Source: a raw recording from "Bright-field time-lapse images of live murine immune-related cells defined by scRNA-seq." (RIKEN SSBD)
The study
Single live mouse cells were filmed in bright field, then isolated by an automated cell picker and profiled by single-cell RNA sequencing, which gave each cell its type. One set covers three cell lines (T cell, leukemia, hematopoietic progenitor), the other primary blood CD4+ T, CD8+ T and B cells.

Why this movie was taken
It is one of many recordings in a collection that pairs label-free movies of single cells with sequencing-defined types; it was not chosen for a particular event. It shows one cell typed as the hematopoietic progenitor line, from the three-line set, imaged as a mixture (inferred from the file name). Greyscale transmitted light, Nikon Ti2-E inverted microscope, 20x objective, one focal plane; there is no reporter, and brightness is optical contrast that depends on focus. 30 frames, 1 min apart, 0 to 29 min. The field is a 32 x 32 µm crop, enlarged 4x to 0.08 µm per pixel (original 0.32 µm), with fixed contrast. The crop appears re-centred on the cell in each frame (inferred), so travel across the dish cannot be read. No treatment or stimulus is recorded; medium, temperature and substrate are unknown.

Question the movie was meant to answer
What do the outline, size and internal texture of this cell look like in bright field, and do they change over 29 min?

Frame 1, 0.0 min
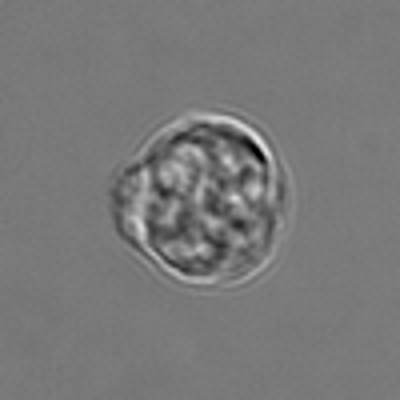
This is a single mouse hematopoietic progenitor-line cell, a type that normally grows in suspension or loosely attached. In such cells a large nucleus usually fills most of the volume, leaving a thin cytoplasm with mitochondria, vesicles and granules. Beneath the membrane, an actin-myosin cortex holds the cell round against internal pressure; where the cortex weakens or detaches, the membrane can bulge as a bleb, and where actin polymerises, it can push out a ruffle or pseudopod. The recording asks whether outline, size and texture hold steady over half an hour without any known stimulus, in a cell whose identity was fixed by its transcriptome.

At the start the cell looks intact: its boundary is sharp and continuous, it spans roughly 13–14 µm, and its interior is densely mottled with micrometre-scale refractile structures, as expected of organelle-rich cytoplasm over a nucleus. The nuclear edge cannot be traced with confidence in this single, unlabelled plane. The cell is not symmetric, because one flank carries a broad, blunt protrusion about 2–3 µm deep, with smoother contents and a bright line at its base. That suggests cytoplasm pushed outward with few large organelles, probably a bleb or a short pseudopod; one frame cannot tell which, or whether it is growing or retracting.

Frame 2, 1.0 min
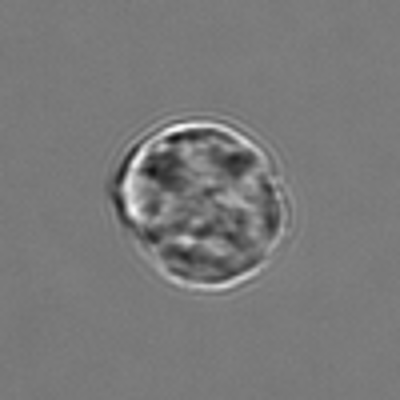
The progenitor loses most of its blunt protrusion within a minute: only a thin rim, about 1 µm deep, remains there, outside a smooth, bright arc. One explanation is that the cortex pulled the bulge back in. In other cells a bleb stops expanding after about 10–30 s, and a re-formed, contracting cortex then retracts it over 1–2 min (PMC4632591). The pace here fits the faster end of that range, but a pseudopod could also withdraw this fast. The cell as a whole does not become rounder; it is now slightly oval, about 14 by 12.5–13 µm, so cytoplasm has probably been redistributed rather than simply taken back.

The interior argues for caution. The earlier mottling cannot be matched to the new pattern, a large change for organelle traffic alone, so the cell may have rolled, carrying the protrusion partly out of the focal plane; a focus shift could add to this. The boundary stays sharp, giving no sign of swelling or lysis. The cell is remodelling its surface, turning, or both.

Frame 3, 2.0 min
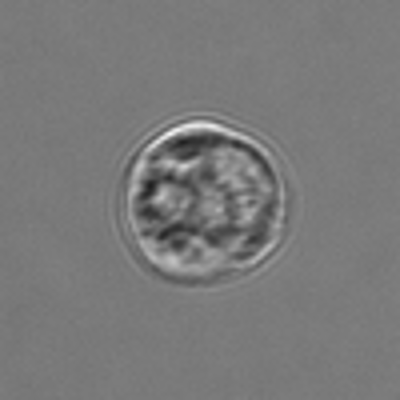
The cell has lost the last of its flank protrusion and is now almost circular, about 13 µm across, as expected if the actin-myosin cortex has finished drawing that membrane back under tension. Rolling could also have hidden it: the internal mottling has again changed too much to match structure by structure, so the cell is probably still turning, with organelle movement and a change in focal depth as possible contributors.

The surface is not fully settled. Opposite the gently peaked margin, about a quarter turn from the old protrusion, a shallow stretch of edge now holds paler, smoother contents, and the sharp boundary beside it bends slightly inward where the two meet. This could be a new, low bulge of organelle-poor cytoplasm, or the earlier one carried round by rotation; its softer edge may partly reflect focus. The cell remains intact, with no sign of swelling or lysis.

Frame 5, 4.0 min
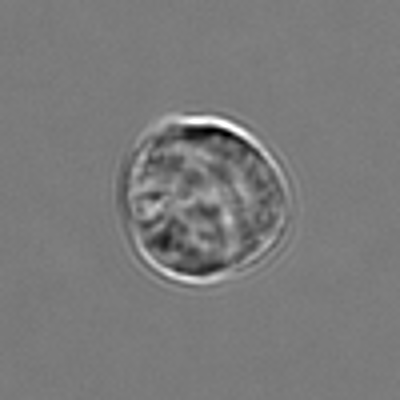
The progenitor keeps reshaping its surface without changing size, which fits a cortex whose grip on the membrane loosens and tightens locally. The pale, low bulge flattens by 3 min, when a thin crescent, about 1 µm deep, lies outside a second contour on the neighbouring flank and a shallow dent marks the opposite shoulder. By 4 min both have gone, leaving a faint, low shoulder further round and a blunt corner on the far side. The bulges could be separate short-lived blebs, one bulge travelling round the cell, or a single feature carried by rolling; one-minute sampling cannot separate these.

The interior changes beyond matching from 2 to 3 min, but from 3 to 4 min part of the coarse central pattern is kept if the cell turned by about 20° in the plane, so some turning is likely. At 4 min, curved bands separate a finely textured crescent beneath the blunt side from coarser contents. This could be the nuclear edge or the base of a broad protrusion, but it is seen only once. The diameter, about 13–14 µm, and the continuous boundary argue against swelling or lysis.

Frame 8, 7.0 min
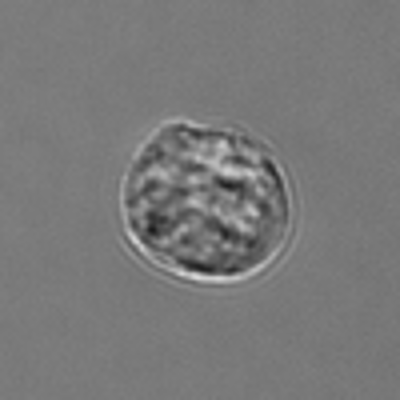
The progenitor pushes out a broad front on one side and partly draws it back, while a second, smaller bulge forms on a neighbouring flank. The blunt side seen at 4 min keeps its place at 5 and 6 min as a rounded cap with smoother contents, and the cell lengthens slightly to about 14 by 12.5 µm. This makes a broad protrusion likelier than the nuclear edge for the earlier crescent. By 7 min the cap has thinned and the cell is rounder.

At 6 min a low, notch-edged bulge lies a quarter turn away; a minute later only a small peak beside a flattened margin remains there. Brief bulging and withdrawal suggest local cortical weakening and recovery, though actin-driven ruffling is possible.

The cap's stable position argues against fast in-plane rolling here. A dark cluster also recurs opposite it, perhaps the same organelles, but most of the texture still cannot be followed, and shifting focus contributes. The cell remains intact, without sustained swelling.

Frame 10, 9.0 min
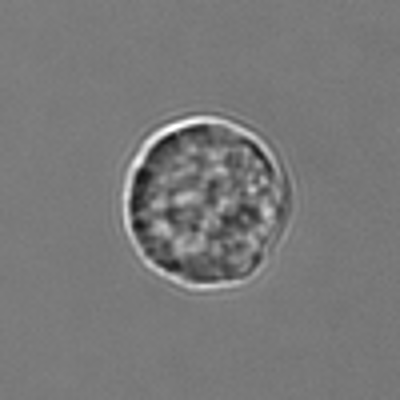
The progenitor keeps exchanging one shallow surface bulge for another, as expected if its cortex loosens and re-tightens at different places. At 8 min a thin, sharply edged crescent, about 1 µm deep, lies outside a second contour near the small peak seen at 7 min. On the opposite flank, smoother cytoplasm fills a blunt corner. By 9 min the crescent has gone and its flank is smoothly curved, while the blunt corner has become a low, pale rim ending in a notch.

Small bright granules lie just inside this second bulge at both 8 and 9 min, probably because larger organelles stay behind as the surface moves outward. They are alike in kind, but they cannot be matched one to one, so a roll is not excluded. Retraction of the first crescent is plausible; a roll or focus change could also hide it, because a cell edge in bright field turns from a bright line to a dark band with an inner bright line as its height changes. Blebs and thin actin-driven ruffles both remain possible. The diameter stays at about 13–14 µm, so this is redistribution without evident swelling.

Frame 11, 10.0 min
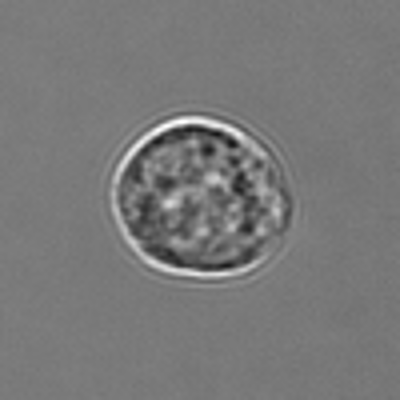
The progenitor has elongated toward the flank that carried the pale rim, which now tapers to a blunt tip. It measures about 14.4 by 12.8 µm, against a nearly round 13.5 µm a minute earlier. Its projected area is almost unchanged, so this looks like a change of shape rather than swelling. One possibility is that cortical tension has become uneven: the sides draw in while the weaker end yields. Actin-driven pushing at the tip could give the same outline, as could a slightly elongated cell tilting in the focal plane.

The notch has softened and the clear rim has shrunk to a small cap. Bright granules now lie almost against the membrane there, with a band of dark clumps behind them. Organelles have probably moved into space that was organelle-poor at 9 min, although the tip's fainter edge means that focus or tilt could contribute. The stretch resembles the mild lengthening at 5–6 min, and one frame cannot show whether this polarity will last.

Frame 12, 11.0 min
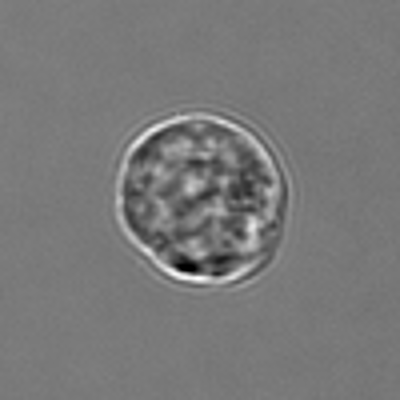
The progenitor stays elongated, but its long axis has swung by about 40°. It now runs obliquely, between the old tip and a new bulge, and the cell measures about 14.4 by 13 µm. The stretch toward the tip was therefore replaced by one in another direction and not simply relaxed. The blunt tip has broadened into a thin, smooth rim along the same flank, outside a brighter inner contour. Cortical tension probably eased there, letting the tip's cytoplasm spread sideways, although tilt or a turn of an already oval cell could give the same swing.

About a quarter turn away, the surface now pushes out as a low, broad bulge, bounded on one side by a shallow dent. Very dark patches lie just beneath its membrane. They could be dense organelles or lipid droplets, or simply the curved bulge acting as a lens. Cytoplasm displaced from the tip may have fed this bulge, but that is a guess.

A dark cluster again lies behind the old tip, but it cannot be matched to the earlier one with confidence, and most other texture has changed, so a turn of the cell is not excluded.

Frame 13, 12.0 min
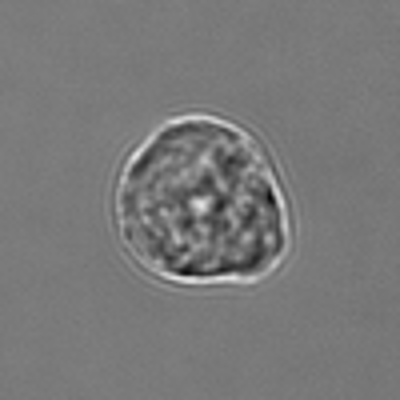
The progenitor takes on an angular outline, drawing in some stretches of surface while others push out. The low, broad bulge of 11 min has flattened into a nearly straight, slightly indented margin. The adjoining flank, where the smooth rim lay, now projects as a blunt corner with granules close to its membrane. The oblique stretch of a minute ago has thus sharpened toward this corner, and the cell measures about 14.7 by 12.5 µm. Cytoplasm probably shifted sideways from the flattening bulge into the corner, under uneven cortical tension. Actin-driven pushing or a tilt could also produce it.

On the bulge's other side, the shallow dent has filled out into a rounded flank with a thin, paler rim, while the shoulder above it has straightened. Projected area is little changed and the boundary is continuous, so there is no evident swelling.

The very dark patches beneath the old bulge have thinned into a band, and similar dark zones now lie under other straightened stretches. This makes edge optics likelier than lipid droplets. Most interior texture still cannot be matched, so rolling or focus change remains possible.

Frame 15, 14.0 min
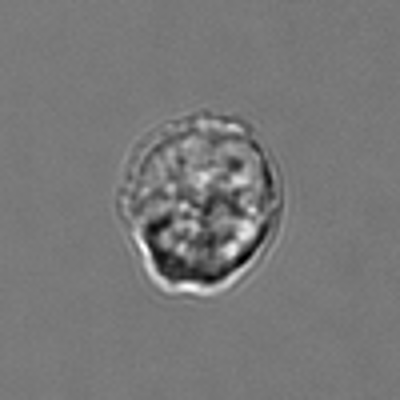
The progenitor briefly rounds up, then takes on its most uneven shape so far, with a thin rim around roughly half the cell and a narrowed, blunt end opposite. At 13 min the corner has rounded off, and a pale bulge lies outside an inner contour on one flank. By 14 min a rim about 1 µm deep covers a neighbouring stretch that had been smooth, ending in a small shoulder on each side. The cell now measures about 14.6 by 13 µm.

The cortex probably contracts around the narrow end and presses cytoplasm toward a weaker side, where membrane detaches as blebs. The rim's knobbly edge also fits actin-driven ruffles, perhaps better than one smooth bleb. This resembles front–rear polarity, but the elongation of 10–12 min kept changing direction, so it may not persist.

A compact, very bright body appears near the centre at 13 min and seems to remain, fainter, with its dark neighbour at 14 min. It could be a large vesicle or granule, or a surface fold acting as a lens. The narrow end's strong bright-and-dark edge, against the rim's faint one, suggests that the two sit at different heights, so tilt may exaggerate the asymmetry. The boundary remains continuous, without evident lysis.

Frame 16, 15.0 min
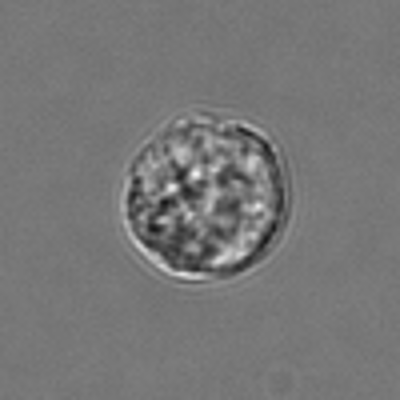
The progenitor abandons its front–rear-like shape within a minute and rounds up to about 13.6 by 13 µm, so this asymmetry was even shorter-lived than the shifting stretch of 10–12 min. The narrow end has broadened into an even curve. The double contour opposite has gone, and granular cytoplasm now reaches almost to the membrane there. Contraction around the narrow end probably eased, letting cytoplasm flow back. The rim could have been pulled in by a re-formed cortex, or filled from behind by organelles; because the crop follows the cell, the frames cannot separate these.

Recovery is incomplete: a low, pale bulge ending in a small notch remains where the rim was knobbliest, beside a slightly flattened flank.

The heavy dark zone at the narrow end has thinned as that end rounded, which fits edge optics or tilt better than a store of dense organelles. A levelling tilt could therefore explain part of the rounding. The boundary remains continuous, without swelling.

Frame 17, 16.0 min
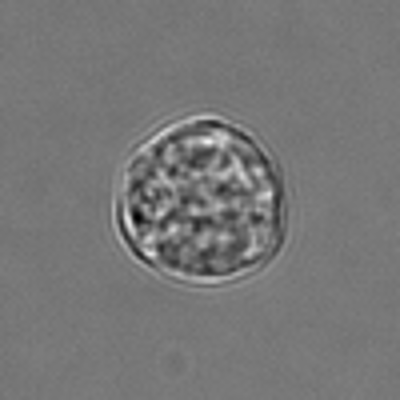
The progenitor smooths the last of its knobbly bulge but pushes out elsewhere, so the surface activity moves rather than stops. The notched, pale bulge has become a smooth, blunt peak, with an evenly textured cap about 1 µm deep outside a bright inner band. The cortex has probably tightened across the notch, pulling the adjoining flank nearly straight, although a small roll could also carry the notch out of focus.

On the flank below that straight stretch, a thin crescent with a sharp inner contour now lies outside the granular cytoplasm, which suggests membrane lifting off as a shallow new bleb, or a low ruffle. A second pale, low corner has formed on the opposite lower flank, where the dark, narrow end used to be. With several weak points at once, no single front is maintained.

The cell stays about 13.3 µm across, without swelling. The texture is again largely unmatched, so tilt or rolling may contribute to these shape changes.

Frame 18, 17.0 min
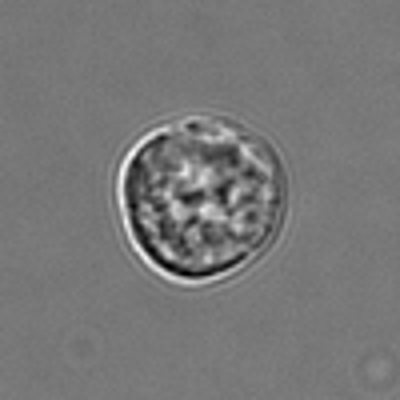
The progenitor smooths one half of its surface and moves its bulging to the other, without changing size (about 13.4 µm across). The straightened flank beside the peak has filled out, and the crescent below it has given way to a single smooth, continuous edge. Cortex has probably re-formed beneath that membrane and tightened evenly, as expected after a bleb is pulled back, although a focus change could merge the two contours.

The former peak has flattened into a faint, granular margin. On its far side, a pale rim 1–1.5 µm deep now lies outside a straight, bright line, probably the base of a new bleb or broad ruffle from which large organelles are excluded. A similar oblique line lay deeper inside at 16 min, so it could instead be a fold brought outward by rolling.

A heavy edge facing a faint rim recalls 14 min, but without the elongation, so tilt may create much of this apparent polarity.

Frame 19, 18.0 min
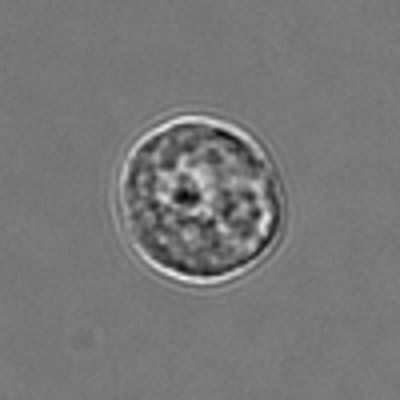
The progenitor keeps its nearly round outline, about 13.6 by 13 µm, and its surface becomes calmer as the pale rim of 17 min gives way to a smooth, sharp edge. Cortex has probably re-formed under that membrane and drawn it in, as after bleb retraction. The faint, granular margin beside it has sharpened too.

On the adjoining flank, a thin, dark crescent less than 1 µm deep now lies outside a short bright band, with a slight shoulder at one end. This could be a new shallow bleb or ruffle, or the remnant of the old rim displaced along the surface. It could also be only the membrane imaged at another height, since this side of the cell has shown a dark outer edge in most frames so far.

A dark cluster near the cell centre, within brighter surroundings, keeps its place, and the central texture as a whole is matched with almost no turn, which is rare in this cell. This argues against a large roll, so the 17 min line is less likely to have been carried out of view. The heavy edge has thinned and contrast is more even, however, so a levelling tilt or focus change may explain part of the rim's loss.

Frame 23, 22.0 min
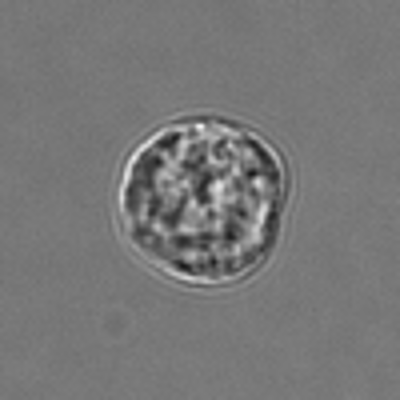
The progenitor passes through the quietest stretch of the recording. From 18 to 21 min its outline stays close to a smooth, nearly round 13.5 µm and shifts by only about 0.2 µm from one minute to the next, against 0.3–0.5 µm earlier, as expected if cortical tension is nearly even. Small features persist on one flank. A shoulder becomes a blunt corner by 19 min, and a smooth rim about 1 µm deep lies below it at 20 min, starting at a notch, and is mostly gone by 21 min. By 22 min a shallow dent marks the flank, with smooth cytoplasm below it outside a bright line: activity may be picking up again.

The return of rims to this flank could mean a weaker stretch of cortex. However, that side has shown the same dark outer edge and bright inner line in most frames since the start, and its outline is no more deformed than the rest. Uneven height or illumination is therefore at least as likely. A thin crescent also appears at 22 min along the neighbouring margin, which was heavy and dark a minute earlier; its sudden paling points the same way.

The dark central cluster of 18 min is lost by 19 min, so organelles may have left the focal plane or the cell may have rolled. From 21 to 22 min, though, part of the central texture is kept, which argues against a large roll then.

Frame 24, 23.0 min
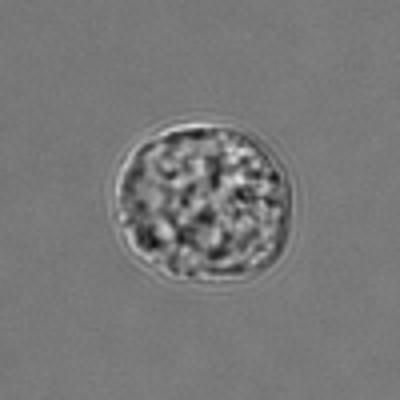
The progenitor ends its quiet spell with a stretch toward the flank that carried the low bulge, and draws in across the perpendicular axis. It now measures about 14.4 by 12.6 µm, against a nearly round 13.3 µm, with little change in projected area, so cytoplasm has probably been redistributed rather than gained. The dent at 22 min has filled out, and the low bulge below it now forms a smooth, curved rim up to about 1 µm deep, with granular cytoplasm close behind. One explanation is that cortex tightening along the flattened sides presses cytoplasm toward a more yielding stretch; actin-driven pushing could look the same.

The thin crescent on the neighbouring margin has gone, replaced by a heavy dark-and-bright edge. The membrane may have been drawn back, but this edge has changed in the opposite way before, which makes tilt or focus as likely.

Finer granules now lie toward the extended flank and coarser clumps opposite, but few can be matched to 22 min, so rolling remains possible. The boundary stays continuous.

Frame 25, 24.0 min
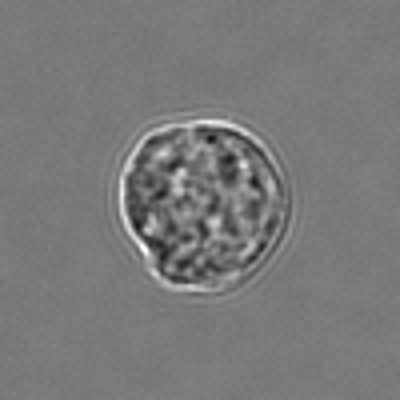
The progenitor gives up its stretch within a minute and pushes out on another side, so cytoplasm again moves toward whichever stretch of cortex yields. It shortens along the former long axis to about 13.4 µm and lengthens across it to about 13.9 µm. Most of that gain is a broad, blunt bulge on one of the sides flattened at 23 min, set off by a sharp dent at one end. Clumps and granules already fill the bulge, so it is probably a lobe of cytoplasm carrying organelles rather than a fresh, clear bleb. The dent may mark cortex that contracts or holds firm beside the weaker stretch.

The flank that carried the rim at 23 min keeps only a thin double contour, and its lower part has straightened, consistent with partial withdrawal of the rim. A shallower dent also appears opposite the new bulge.

The edge has brightened around most of the cell and the texture is largely unmatched, so a focus shift or rolling may contribute. Size gives no clear sign of swelling, and the boundary stays continuous.

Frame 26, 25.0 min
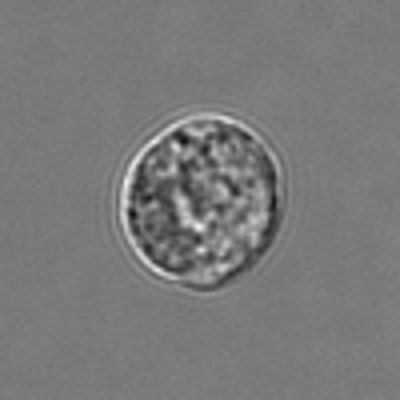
The progenitor smooths out its dents and gathers the broad bulge into a small, blunt corner, so the sharp dent at 24 min was a passing fold or constriction and not a lasting contractile ring. That flank is now evenly curved with a continuous bright edge, as expected if cortical tension evened out and the cytoplasm on both sides levelled. The opposite dent has also filled out into a gently peaked end with a pale cap beneath the membrane.

The remaining corner holds paler, smoother cytoplasm than the clump-filled lobe before it. Organelles may have moved back as the lobe shrank, or a small new bleb may have formed there. Beside it, the flank that carried the 23 min rim has lost its double contour and its lower part is nearly straight, consistent with the rim being drawn in. Its edge is now broad and dark while the opposite edge stays bright, so tilt may contribute.

The cell measures about 14.2 by 12.9 µm, with little change in projected area. Interior texture is again largely unmatched, leaving rolling possible.

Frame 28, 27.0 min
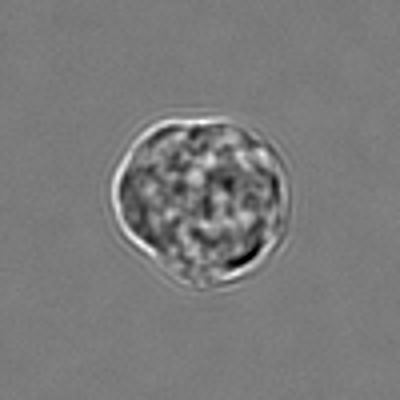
The progenitor first holds its stretch, then redistributes cytoplasm sideways. At 26 min it is still about 14.2 by 12.4 µm: the blunt corner has rounded off, the flank that carried the 23 min rim has filled into a smooth curve, and the opposite margin has turned faint and granular. By 27 min that margin is a broad, sharply edged lobe between straightened or slightly indented shoulders, while the peaked end has flattened. The cell now measures about 13.9 µm across the former short axis and 13–14 µm along the old long one, where a faint granular margin blurs the edge, without clear swelling. Cortical tension at the peaked end and shoulders probably pressed cytoplasm into a yielding side.

A pale central streak persists from 25 to 26 min, and the texture around it is matched if the interior turned by about 15–20° in the plane. The outline's long axis did not turn with it, so the cell's contents or whole body rotated modestly while the surface reshaped on its own. No such match exists from 26 to 27 min, leaving rolling or refocusing possible. The finely textured zone beside the streak at 26 min could be nucleus, but is seen only once. The very dark crescent at 27 min is probably edge optics.

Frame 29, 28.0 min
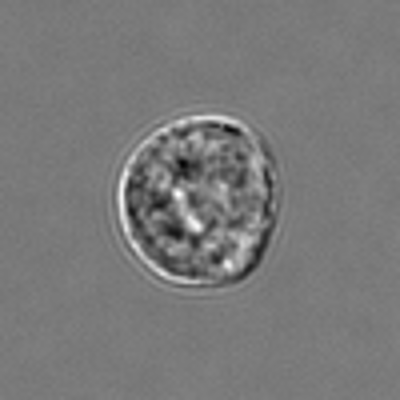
The progenitor draws its broad lobe back in and rounds off that half, so the sideways spread at 27 min was another passing shift of cytoplasm. Lobe and shoulders merge into one smooth, continuous arc, and the faint granular margin below them sharpens, as expected if the cortex re-formed and tension evened out. The cell narrows across the lobe axis from about 13.9 to 12.6 µm while measuring about 13.7 µm in the other direction. Projected area shows no clear change, so cytoplasm was moved rather than lost.

The opposite flank again carries a thin rim, less than 1 µm deep, outside a beaded inner contour. It could be a shallow bleb or ruffle, but a dark outer edge has marked this side in most frames, so membrane seen at another height is as likely, and the rim does not by itself show a weaker site. Below it the margin has straightened.

The very dark crescent has gone, supporting edge optics. A bright, two-knobbed streak near the centre could be the earlier pale streak back in focus, but the texture between is too altered to tell, so rolling remains possible.

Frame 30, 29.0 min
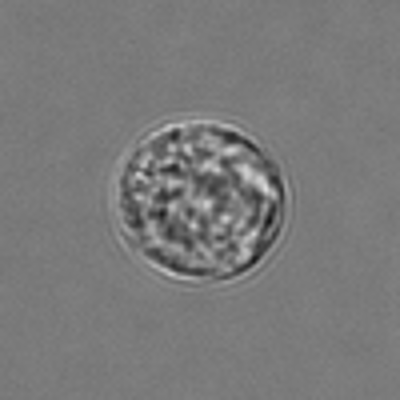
The progenitor ends the recording still shifting cytoplasm: it widens toward the flank with the rim, from about 12.6 to 13.3 µm, and shortens across it from 13.6 to 12.8 µm, with little change in projected area. The thin, beaded rim there is now a smoother, lens-shaped space up to about 1 µm deep, outside a clear inner contour. Membrane may have lifted further from the cortex as a shallow bleb, although a ruffle, a fold or the changed focus could look the same. The opposite margin turns from bright and sharp to faint and granular, and the two-knobbed streak is lost, so refocusing, tilt or rolling contributes.

Over 29 min, this unlabelled cell stays intact at roughly 12.5–14.5 µm, with repeated shallow bulges, brief stretches and one calmer spell at 18–21 min, but no lasting polarity, division or lysis. That fits a suspension-type cell with a restless cortex. The internal texture is not a stable fingerprint from minute to minute: it could be matched clearly in only a few intervals, and one focal plane cannot separate organelle movement from rotation.

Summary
In cells of this type, an actin-myosin cortex normally holds the cell round against internal pressure; where it weakens, membrane can bulge and cytoplasm shift. This unlabelled progenitor behaved in a way that fits this, though neither cortex nor tension was seen. It began with a blunt, smooth protrusion 2–3 µm deep (0 min), which was lost by 2 min through retraction, rolling or both. Shallow rims about 1 µm deep then appeared and flattened at changing sites, mostly within one or two minutes (e.g. 9, 14 and 17 min). The cell stretched briefly and in changing directions (5–6 min; 10–12 min, with the long axis swinging by about 40°; 14, 23 and 25–26 min) and rounded up between (9, 13, 15 min). From 18 to 21 min it was quietest: nearly round, its outline shifting only about 0.2 µm per minute, against 0.3–0.5 µm in most other minutes. A new stretch ended this at 23 min. A broad lobe formed at 27 min and was drawn in by 28 min. Lasting polarity, division and lysis were not seen. Tilt, rolling and refocusing probably contributed to many of these changes.

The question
The movie answers partly. Outline: clear. The cell is round to slightly oval, with a continuous boundary that keeps changing locally (protrusion at 0 min, notched rim at 9, knobbly bulge at 15, stretch at 23, lens-shaped rim at 29) and is calm only at 18–21 min. Size: the cell mostly spans 12.5–14.5 µm, without sustained swelling or shrinkage; volume cannot be read from one plane. Texture: partly. The interior is always densely mottled, but its pattern rarely matches from one minute to the next, and no nuclear edge can be identified. Whether organelles moved or the cell turned stays unresolved. One cell cannot show what typifies its line.

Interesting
1. Surface activity is uneven in time: a calm spell at 18–21 min separates two restless periods. This could reflect slow changes in cortical tension, or a cell that briefly settled on the substrate and stopped rolling. Confidence is moderate for the calm, low for its cause. Rims also seemed to favour one flank, but that side has a dark outer edge in most frames and no extra deformation. Two other recordings of the set show a similar edge bias, each toward its own side, so this preference is probably optical. Test: membrane and F-actin reporters in 3D at 1–5 s intervals, with a fixed surface bead.

2. Many bulges looked smooth, with granules held behind a bright inner line (0, 9, 29 min), whereas the lobe at 24 min contained clumps. Two kinds of protrusion may exist: organelle-poor blebs or ruffles, and bulk cytoplasmic shifts. A bright inner line alone is weak evidence, because edge height can produce it. Confidence is moderate to low for the difference, low for mechanism. Test: the same reporters with blebbistatin and an Arp2/3 inhibitor. Blebs should fall when myosin is blocked; Arp2/3 inhibition should remove ruffles but may add blebs, as it does in an epithelial line (PMC4072770).

3. Texture usually lost its match within a minute. It was clearly kept at 17–18 min with almost no turn and at 25–26 min with a turn of about 15–20°, and partly at 3–4 and 21–22 min. This could mean vigorous organelle mixing, intermittent rolling or both; the matched turns show that some rotation occurs. Confidence is high for the loss of matching, low for its main cause. Test: labelled nucleus and mitochondria in fast z-stacks, with cells gently immobilised.

